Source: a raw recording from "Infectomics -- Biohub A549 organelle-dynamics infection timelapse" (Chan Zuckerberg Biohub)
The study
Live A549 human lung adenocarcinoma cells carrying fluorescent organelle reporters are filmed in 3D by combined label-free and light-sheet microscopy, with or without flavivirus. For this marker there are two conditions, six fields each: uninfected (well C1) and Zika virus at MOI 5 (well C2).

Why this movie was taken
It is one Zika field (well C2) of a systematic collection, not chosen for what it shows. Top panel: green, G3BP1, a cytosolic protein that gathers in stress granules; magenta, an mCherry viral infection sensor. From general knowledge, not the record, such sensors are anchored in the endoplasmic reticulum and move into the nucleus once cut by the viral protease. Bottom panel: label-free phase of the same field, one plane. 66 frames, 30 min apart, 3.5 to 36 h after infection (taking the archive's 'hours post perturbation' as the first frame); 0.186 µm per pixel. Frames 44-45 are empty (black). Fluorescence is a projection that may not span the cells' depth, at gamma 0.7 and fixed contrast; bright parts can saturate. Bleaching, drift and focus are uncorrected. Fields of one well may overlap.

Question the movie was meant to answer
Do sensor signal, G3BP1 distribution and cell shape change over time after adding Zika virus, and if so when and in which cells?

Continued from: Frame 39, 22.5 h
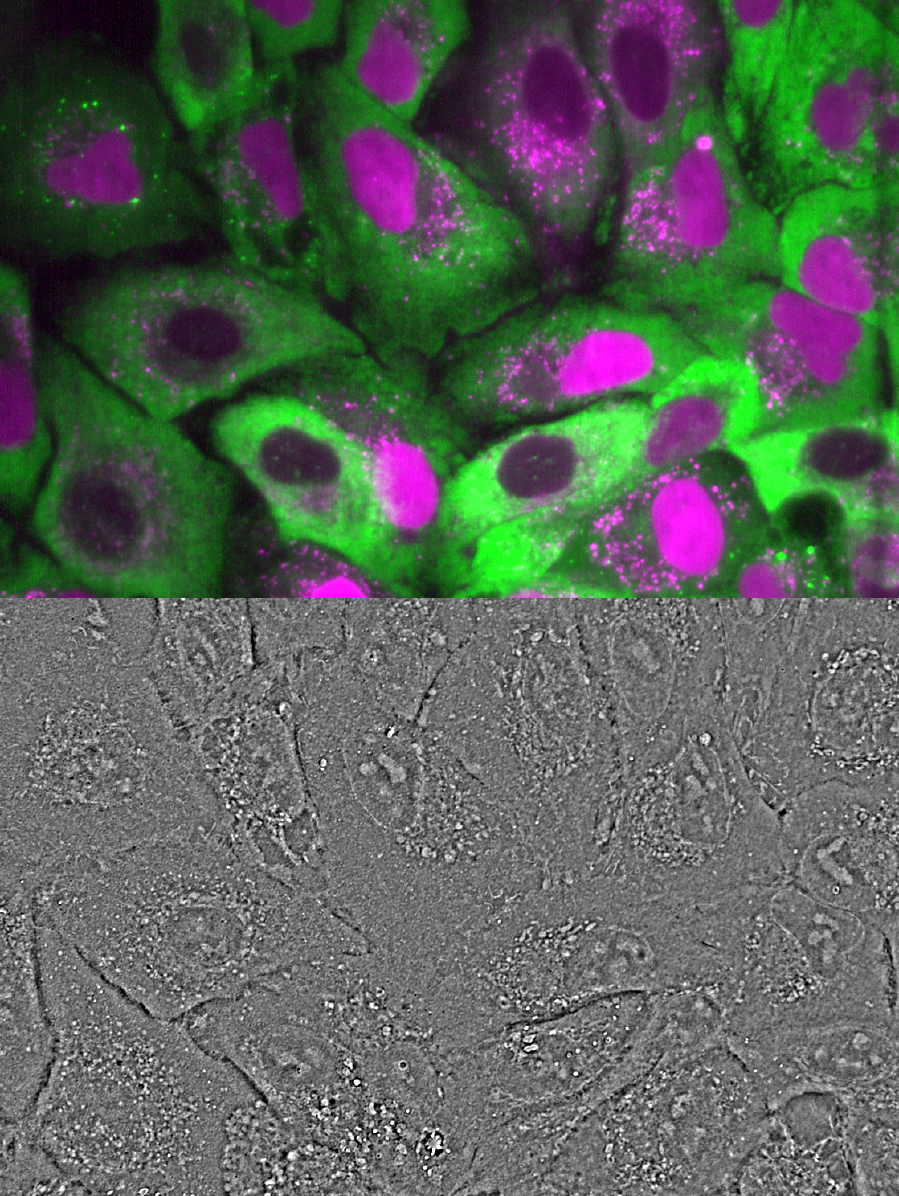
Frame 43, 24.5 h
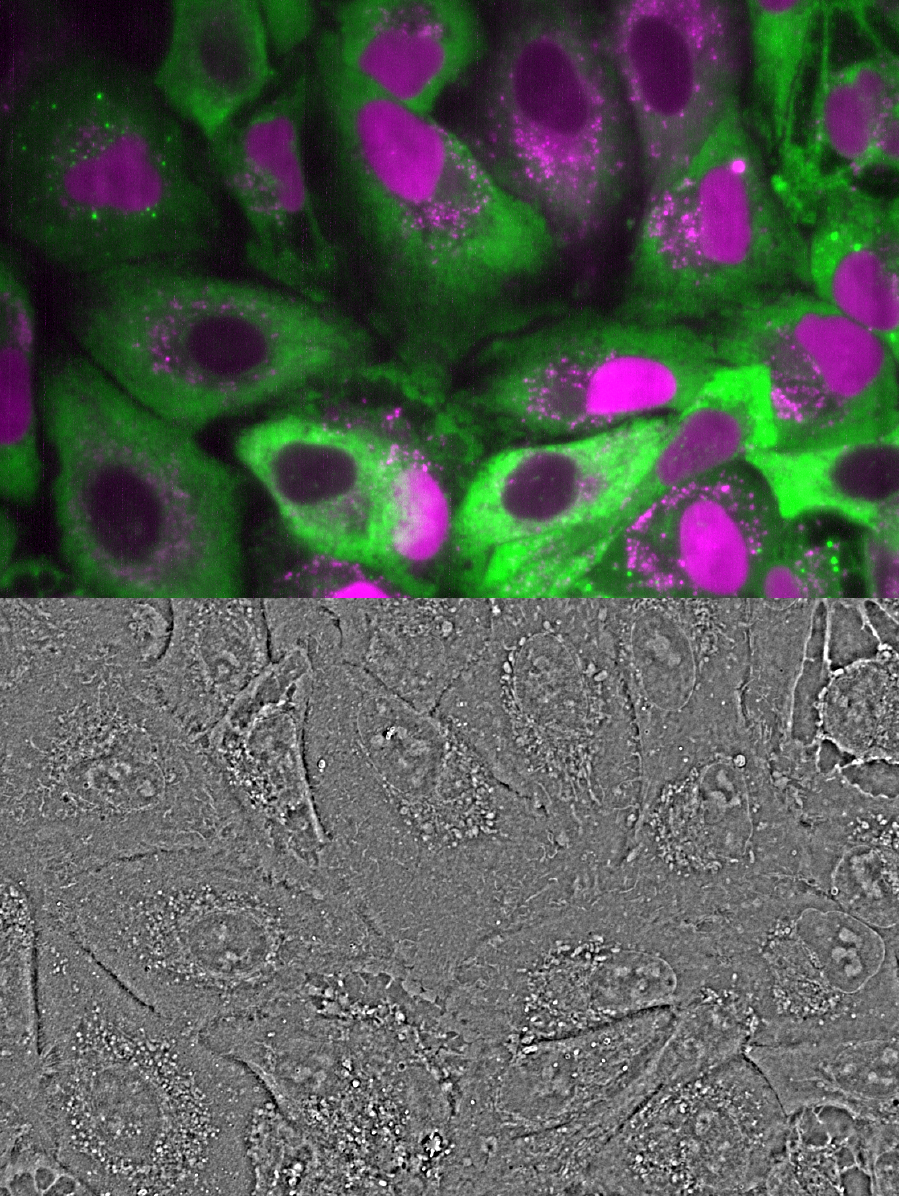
Some sensor-positive cells now begin to lose their spread shape or their nuclear label, the first plausible cytopathic changes here. The cell at the upper right draws its G3BP1-filled sheet in around the nucleus. From 23.5 h phase shows a sharp-rimmed body, and by 24.5 h thin G3BP1-containing strands span cleared spaces, probably retraction fibres still anchored to the substrate. Its nucleus keeps a distinct mCherry-labelled outline, unlike the mitotic cells. Loss of adhesion from viral stress is therefore likelier than division, though its fate is open. The cell with the brightest lower-left nucleus also frays along its upper margin.

The nucleus beneath the high-G3BP1 daughters, until now among the three brightest, loses about a third of its mCherry between 23.0 and 24.5 h. The equally bright nucleus just above does not fade, so focus or bleaching is unlikely; leakage or loss of the protein is possible, in a cell that is still attached.

The neighbour just below the retracting cell had smooth G3BP1 at 22.5 h but carries bright G3BP1 dots from 23.0 h. These could be stress granules, or membrane shed by the retracting cell. Dots persist in the upper-left cell and beside the lower-right void, which becomes partitioned. Dark nuclei in the left-hand cells and the 16 h high-G3BP1 daughters show no clear sensor gain, so responses remain asynchronous.

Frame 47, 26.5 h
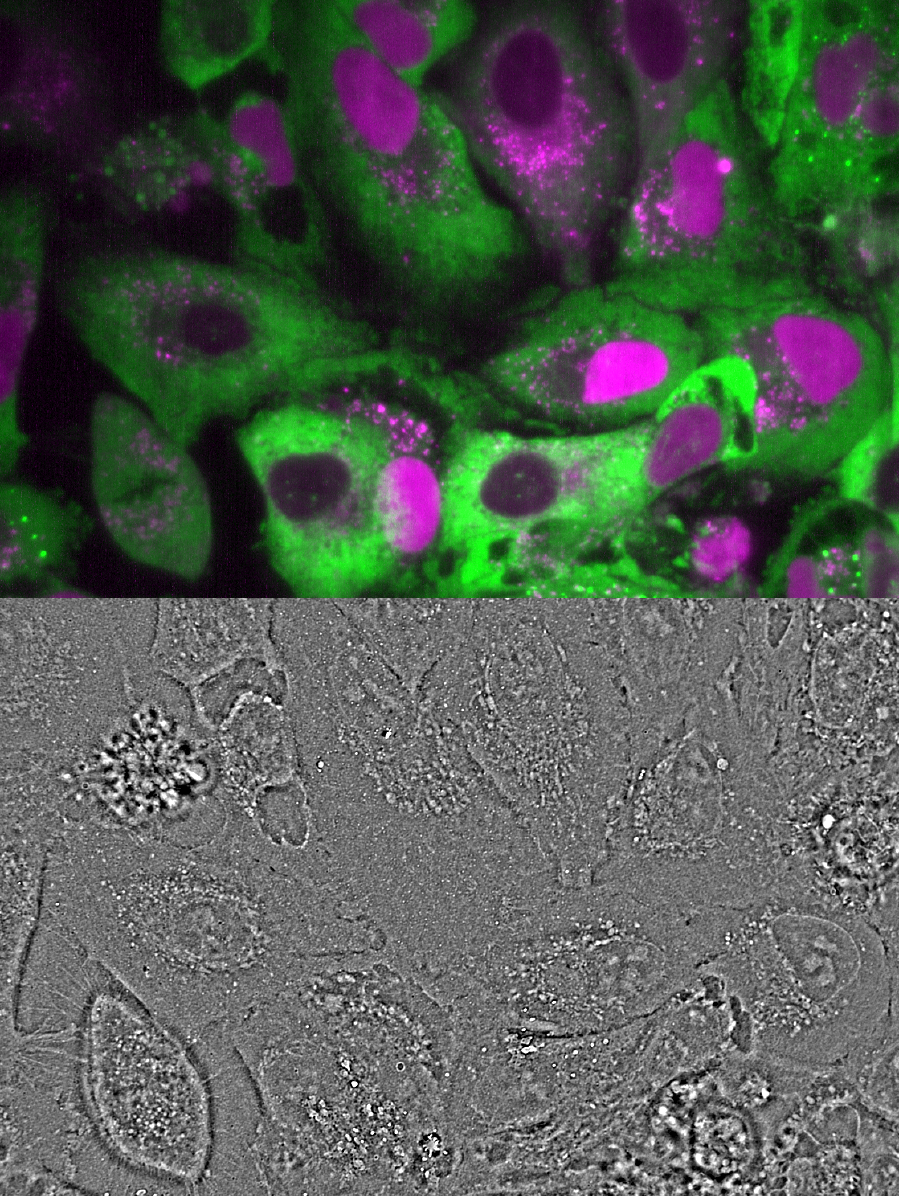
Sensor-positive cells now begin to die. Three go: the upper-left cell with G3BP1 dots, the dotted cell at the right margin and the bright-nucleus cell beneath the high-G3BP1 daughters. By 26.0 h, after an unrecorded hour, the upper-left cell is a mass of blebs that has lost most G3BP1 and nuclear mCherry, and the lower-right cell keeps only a shrunken, clumped mCherry body. The right-margin cell is rounded but still full of G3BP1 at 26.0 h, then blebbed and nearly empty by 26.5 h. Apoptotic-like blebbing followed by membrane rupture would fit; the death pathway is untested.

G3BP1 dots preceded two deaths, while the third cell had smooth G3BP1 and one of the three brightest nuclei, already fading before it died. The other two brightest nuclei survive, and so does the lower-right cell that has carried dots since 16.5 h, so neither sensor level nor dots alone set the timing.

The retracted upper-right cell has re-spread, now with G3BP1 dots, so its detachment was reversible rather than early death. By contrast, a dark-nucleus left-hand cell rounds with retraction fibres and a central G3BP1-poor band, probably metaphase.

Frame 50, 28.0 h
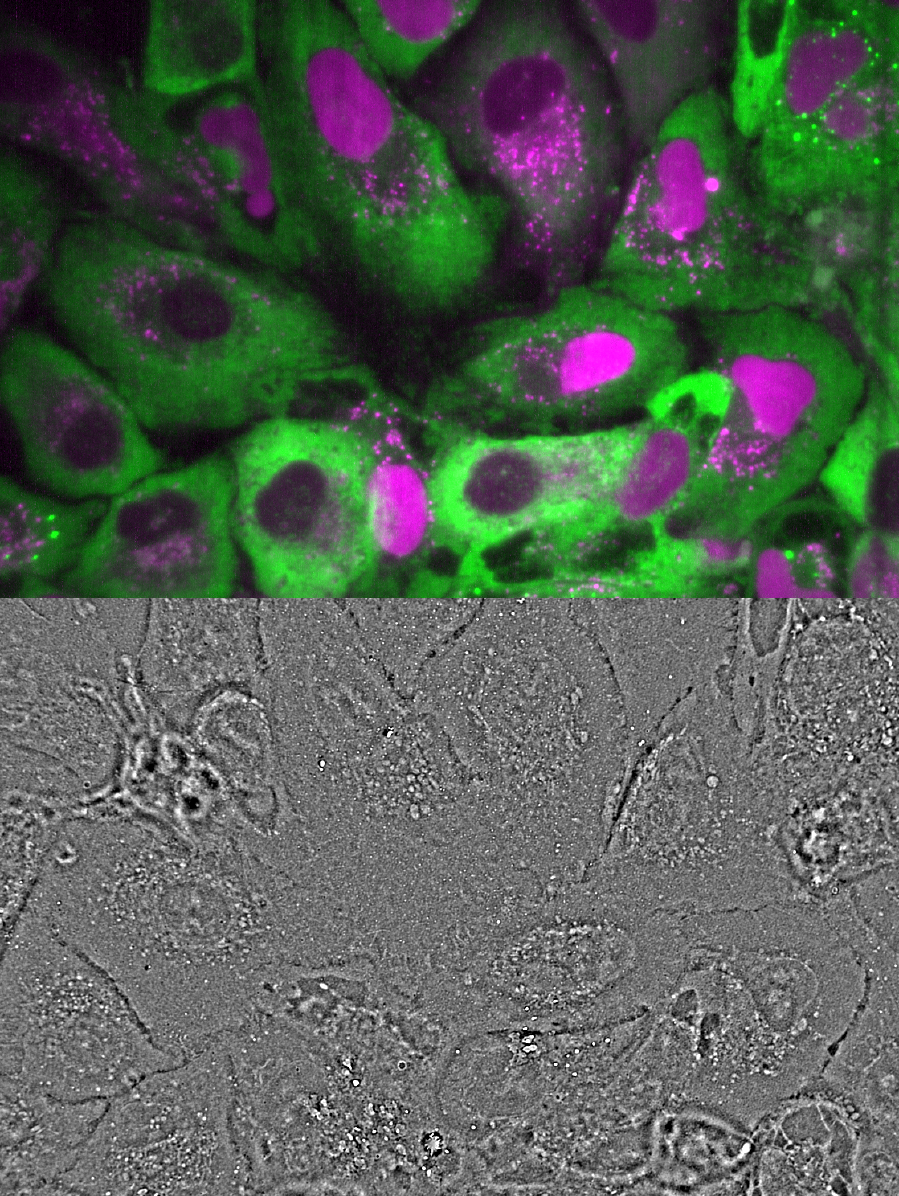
Division and death continue side by side, in cells with opposite sensor states. The dark-nucleus left-hand cell finishes mitosis: by 27.0 h it has become two re-attached daughters, and by 28.0 h both are flat, with reformed, still sensor-poor nuclei. This confirms the earlier G3BP1-poor band as a metaphase plate.

The three dead cells meanwhile break down. The upper-left corpse loses its remaining fluorescence while its blebs collapse into a stranded residue, and a puncta-bearing neighbour spreads alongside it. The lower-right mCherry body flattens and is largely gone by 28.0 h, probably through protein leakage and fragmentation, though debris may have drifted away. Neighbours partly cover the vacated space, so the survivors remain motile.

The re-spread upper-right cell keeps its G3BP1 dots without dying, so dots do not predict imminent death. Its probable protease-positive neighbours mostly stay attached. The nucleus right of the high-G3BP1 cells turns from a smooth oval to heart-shaped and gains about a quarter in sensor signal. The nucleus of the void-bearing slender cell beside the upper-left corpse is strongly bent and by 28.0 h pushes out a round bulge at one end, which ordinary cytoskeletal pressure or a weakening envelope could produce.

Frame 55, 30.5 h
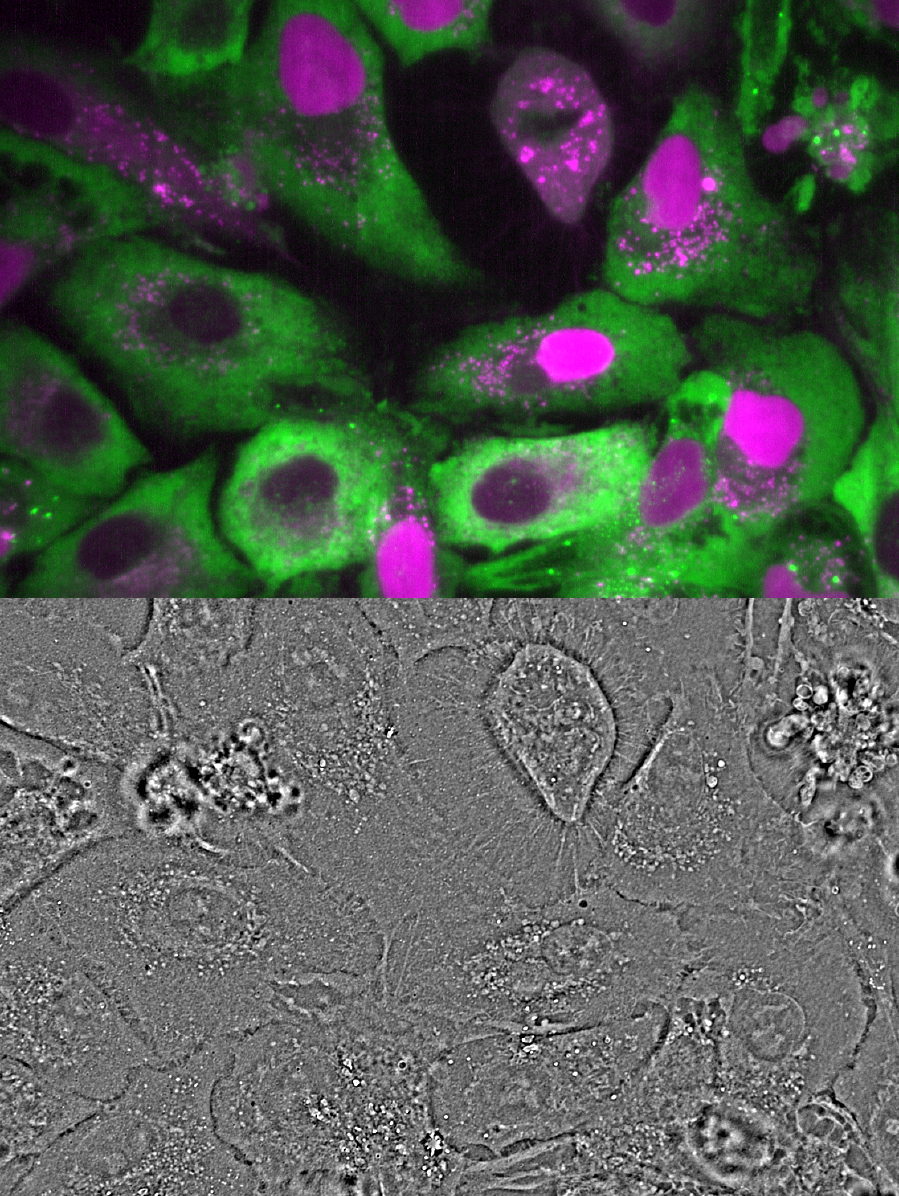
Death spreads to two more probable protease-positive cells while another dark-nucleus cell enters mitosis. The upper-right dotted cell is still attached at 30.0 h, but by 30.5 h it has collapsed into blebs, lost most G3BP1 and kept only shrunken mCherry bodies. Its G3BP1 dots thus preceded death by about 4 h, so they may mark a stressed state without setting its end. The slender cell with the curved nucleus beside the upper-left corpse fails more visibly in stages: its nucleus is pinched into bead-like lobes from 28.5 to 29.5 h, contracts at 30.0 h, and has dispersed amid fresh blebs by 30.5 h. It had voids but no obvious prior dots, so visible granules are not required.

The puncta-rich upper central cell rounds with radiating retraction fibres and a central sensor-poor band, probably metaphase chromosomes. Having had a dark nucleus, it fits division rather than death.

The heart-shaped right-hand nucleus keeps gaining sensor and now reaches the brightest class, so new accumulation continues this late. In several bright-nucleus survivors, G3BP1 is depleted from a juxtanuclear zone, sharpest beside the central oval nucleus. Zika gathers ER into perinuclear replication compartments [PMC10754076] that could exclude cytosol there, but uninfected cells show fainter perinuclear zones too, so crowded Golgi or lysosomes could explain it.

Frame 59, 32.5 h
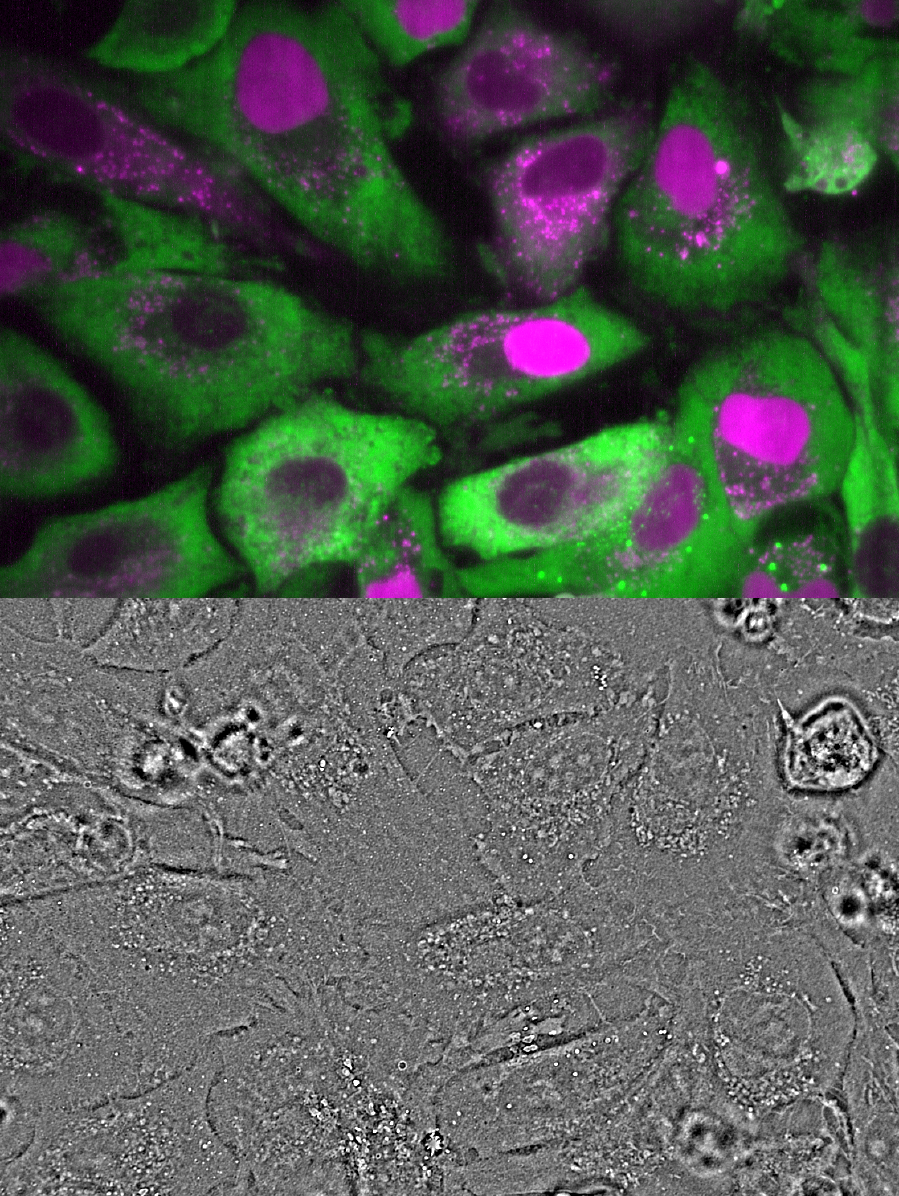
The puncta-rich upper central cell completes mitosis, confirming the metaphase reading. It is two angular, still partly anchored daughters by 31.0 h. Both have recognisable nuclei by 31.5 h and are broadly spread by 32.5 h. Their nuclei stay sensor-poor although both inherit abundant puncta, so a large punctate mCherry store does not by itself produce nuclear signal.

The dead upper-right cell changes from separate blebs into one compact, sharp-rimmed body between 31.5 and 32.0 h, while its mCherry bodies disappear. Diffuse G3BP1 remains, so protein loss is less complete than I implied. The blebs may have coalesced, though a neighbour rounding there or taking up debris is possible.

The brightest nuclei persist in attached cells. Beneath the right-hand one, the puncta-filled, G3BP1-poor zone becomes more sharply bounded, consistent with a growing membrane compartment but not specific to Zika. The holes in the G3BP1-rich crescent around the moderately labelled nucleus beside it close up by 32.5 h, as gaps in a mobile sheet would. The larger void next to the lower-right dotted cell persists, so it may be a vacuole or a stably thinned part of that cell. G3BP1 dots persist around the moderately labelled nucleus and in the lower-right cell.

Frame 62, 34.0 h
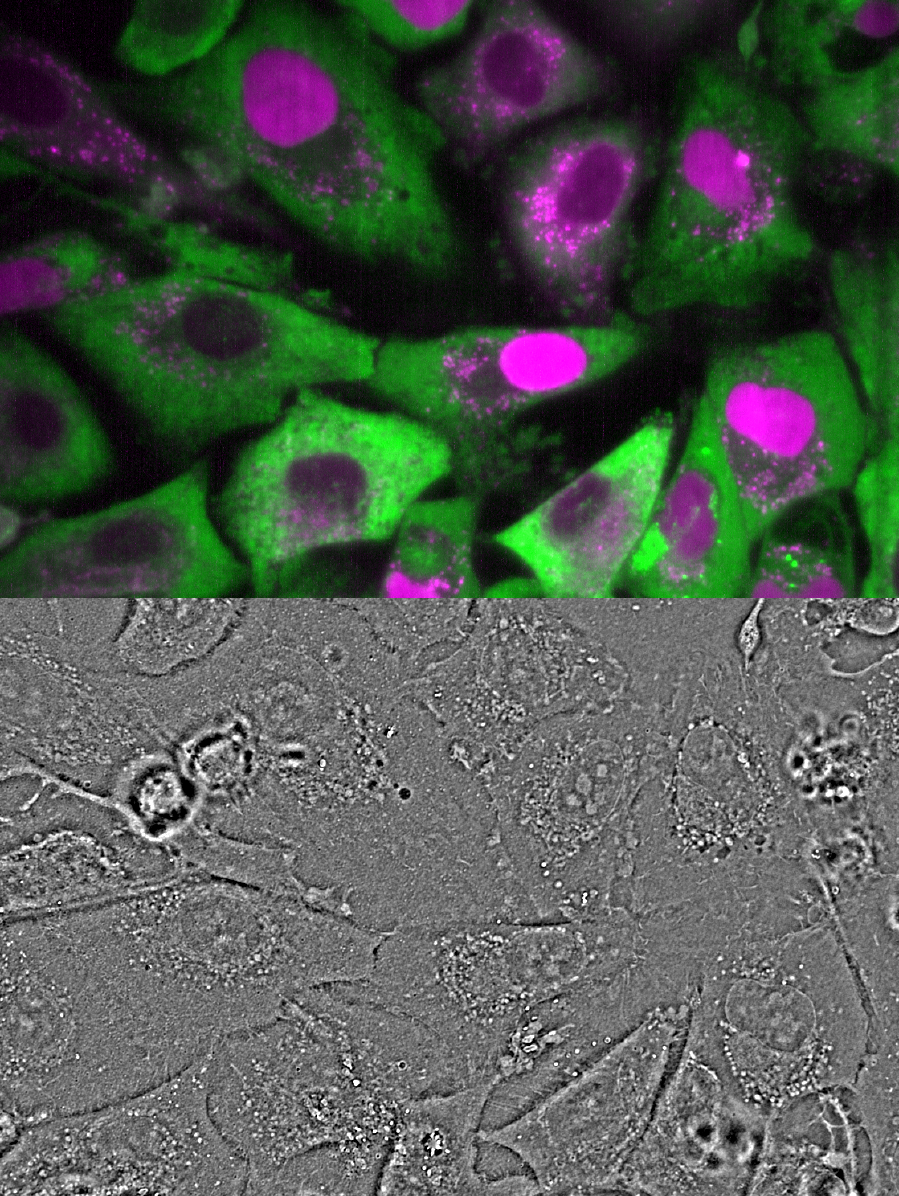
No new deaths are evident, but the compact upper-right body completes its breakdown. It still holds diffuse G3BP1 with round G3BP1-free voids at 32.5 and 33.0 h, and has lost nearly all signal by 33.5 h, leaving clustered blebs. This fits late membrane rupture after apoptotic-like death, about 3 h after collapse, and weakens the idea that a living neighbour had rounded there.

The right-hand high-G3BP1 cell contracts into a taut triangle, opening a gap beside the moderately labelled cell. A bright, clumped G3BP1 patch appears inside that moderately labelled cell, beside its nucleus, at 33.5 h and is larger by 34.0 h, several micrometres across. It stays with this cell as the gap opens, so it is not part of the high expressor. The cell narrows and shows fewer G3BP1 dots as the patch grows; the dots may be joining it, dissolving or leaving view. The patch is far larger than a typical stress granule, so a protein aggregate is as likely.

The two brightest nuclei remain intact, so strong sensor signal is still compatible with survival. The upper central daughters move apart, with nuclei remaining sensor-poor and puncta clustered nearby.

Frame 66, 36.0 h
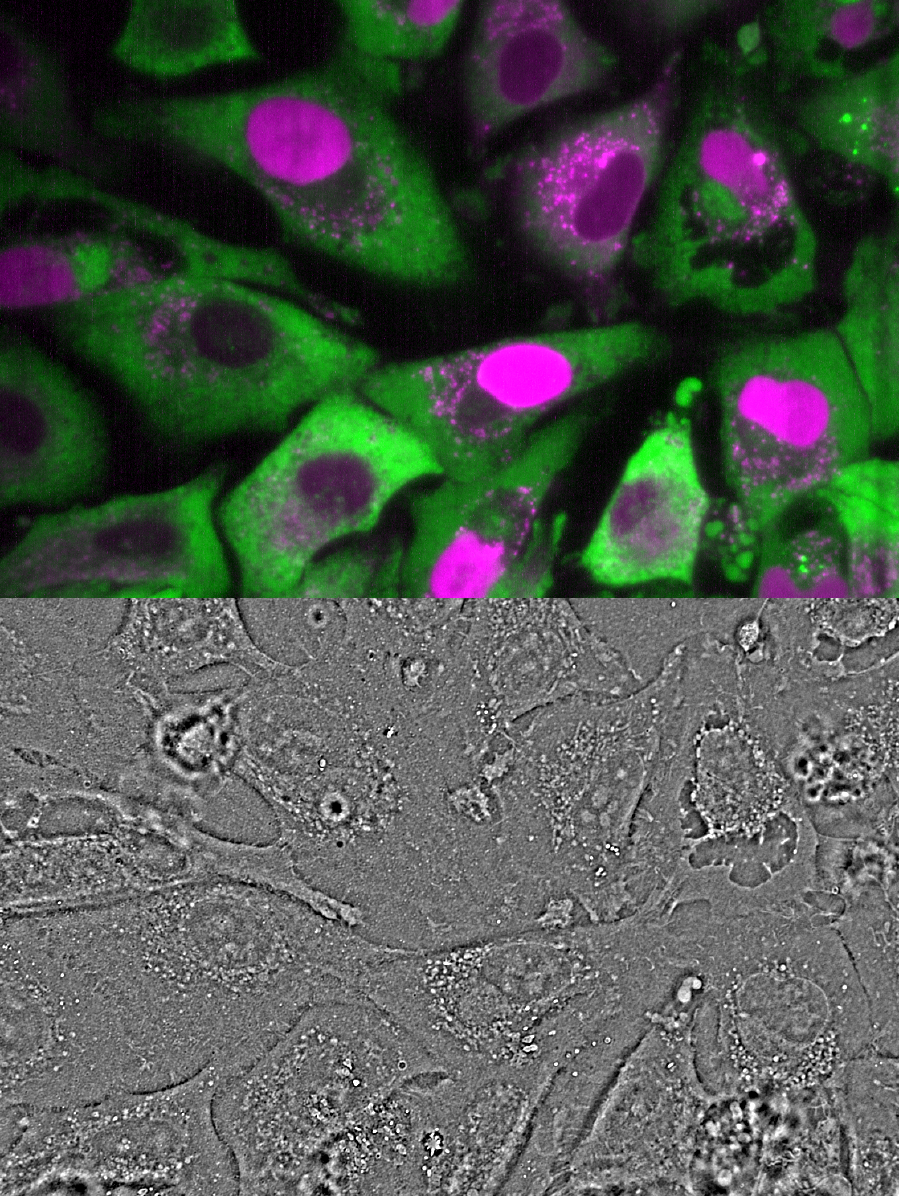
Another probable protease-positive cell dies. The moderately labelled, dotted cell at the lower right is attached at 35.0 h but by 35.5 h is a cluster of blebs with no recognisable nucleus, and by 36.0 h fewer G3BP1-filled blebs remain. Its bright G3BP1 patch stays with the cell until 35.0 h and is lost as it blebs. Tracked back, this cell is a daughter of the first high-G3BP1 division, whose nucleus was dark until about 17 h, so its death follows roughly 18 h after its sensor began to rise.

The right-hand cell above opens small G3BP1-free holes at 34.5 h, which merge below its nucleus by 36.0 h. Their scalloped phase edges favour tearing or retraction of a thin sheet over vacuoles, probably from failing adhesion under tension. New G3BP1 dots appear in a cell near the right margin from 34.5 h, possibly stress granules, while the lower-right cell still holds the dots it has carried since 16.5 h.

The brightest nuclei still survive, one in a cell spreading up from the lower edge, while dark nuclei stay dark. Infection therefore probably remains asynchronous, with sensor level a poor predictor of death.

